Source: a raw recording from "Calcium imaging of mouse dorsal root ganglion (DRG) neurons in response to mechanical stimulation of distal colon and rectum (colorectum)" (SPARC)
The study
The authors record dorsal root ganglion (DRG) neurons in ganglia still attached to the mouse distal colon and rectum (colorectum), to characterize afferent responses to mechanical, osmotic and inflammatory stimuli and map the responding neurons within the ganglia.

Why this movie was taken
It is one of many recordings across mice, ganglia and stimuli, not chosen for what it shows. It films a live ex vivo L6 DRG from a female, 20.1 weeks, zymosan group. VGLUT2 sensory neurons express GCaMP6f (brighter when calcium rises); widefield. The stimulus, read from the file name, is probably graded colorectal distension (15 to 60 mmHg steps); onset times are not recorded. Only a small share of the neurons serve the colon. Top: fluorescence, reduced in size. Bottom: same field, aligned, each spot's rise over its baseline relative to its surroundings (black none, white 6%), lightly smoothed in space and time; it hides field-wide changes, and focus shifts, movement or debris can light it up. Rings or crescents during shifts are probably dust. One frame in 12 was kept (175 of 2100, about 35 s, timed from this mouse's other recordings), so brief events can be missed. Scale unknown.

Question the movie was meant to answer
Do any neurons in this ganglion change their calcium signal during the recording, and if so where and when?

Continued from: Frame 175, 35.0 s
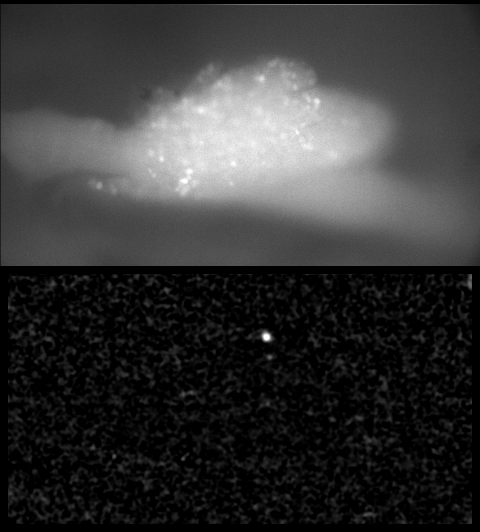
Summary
DRG neurons carry signals from the periphery to the spinal cord. Spikes invading their somata open voltage-gated calcium channels, and GCaMP6f reports the calcium entry. The ganglion was displaced four times for about 5 s each, from about 5.6, 12.1, 18.5 and 25 s: barely at first, then by about half, one and two soma widths. This matches the published protocol of 5 s distension steps at 15, 30, 45 and 60 mmHg (PMC6513768), and two other distension recordings from this mouse move with the same rhythm. The upper-edge neuron probably responded from the first displacement (2-3%) and clearly later, peaking near 8% at 22.9 s. The upper-middle and shoulder neurons joined at the second and rose again with the third and fourth, each time easing during the hold or falling after it. A fourth neuron, between the upper-middle and upper-edge cells, climbed from about 28.5 s, late in the last displacement, kept rising after it ended, reached about 11% and began to recover after 33.4 s. Recruitment was therefore sparse, graded and cell-specific.

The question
Yes. Four neurons change their calcium, and a weak fifth beside the upper-middle cell probably does (30.4 to 35.0 s). The fourth neuron is clearest: it rises while position-linked signals fade (30.0 to 30.4 s). The upper-edge cell persists through the shifts at 23.5 and 24.9 s. The upper-middle and shoulder cells rise 0.2 to 0.4 s after the shifts and change while the tissue is held still (19.3 to 23.5 s, 25.5 to 29.6 s). The same four somata also respond in another recording of this ganglion at matching focus, taken during luminal flow, which argues for colonic afferents rather than movement artefacts. The lower-margin somata at 29.6 s mostly reflect displacement or focus. A deep hazy cell inward from the shoulder (4.8, 9.3, 14.3 s) and a lower-margin patch (18.5 s) stay unproven. Pressure is inferred from the movement, and sparse sampling could hide brief responders.

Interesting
1. The fourth neuron fires late and outlasts the stretch by about 5 s, and during luminal flow it also starts about 7 s after the others. Slow recruitment may be a property of this cell, through after-discharge, a slow mediator released in the wall, or slow calcium clearance. The sustained signal is certain; its cause is not. Recording the soma's spikes with logged pressure, then blocking mitochondrial calcium exchange, would separate these.

2. The neurons seem to differ in threshold: upper-edge at the first displacement, upper-middle and shoulder at the second, the fourth only at the largest. The upper-edge cell climbs late in the third, while the shoulder cell adapts. They may be afferents with different thresholds and adaptation, yet all four also sense flow, so they do not fit the purely high-threshold class (PMC6513768). Confidence is moderate. Randomized pressure steps would separate threshold from order and fatigue.

3. Responses follow displacement closely. Colonic endings may have fired, or traction may have excited the nerve or ganglion directly. The flow recording also moves the ganglion rhythmically, without matching calcium swings in three of the cells, which makes traction less likely. Tugging the nerve without distension, and silencing colonic endings with local lidocaine, would test this.

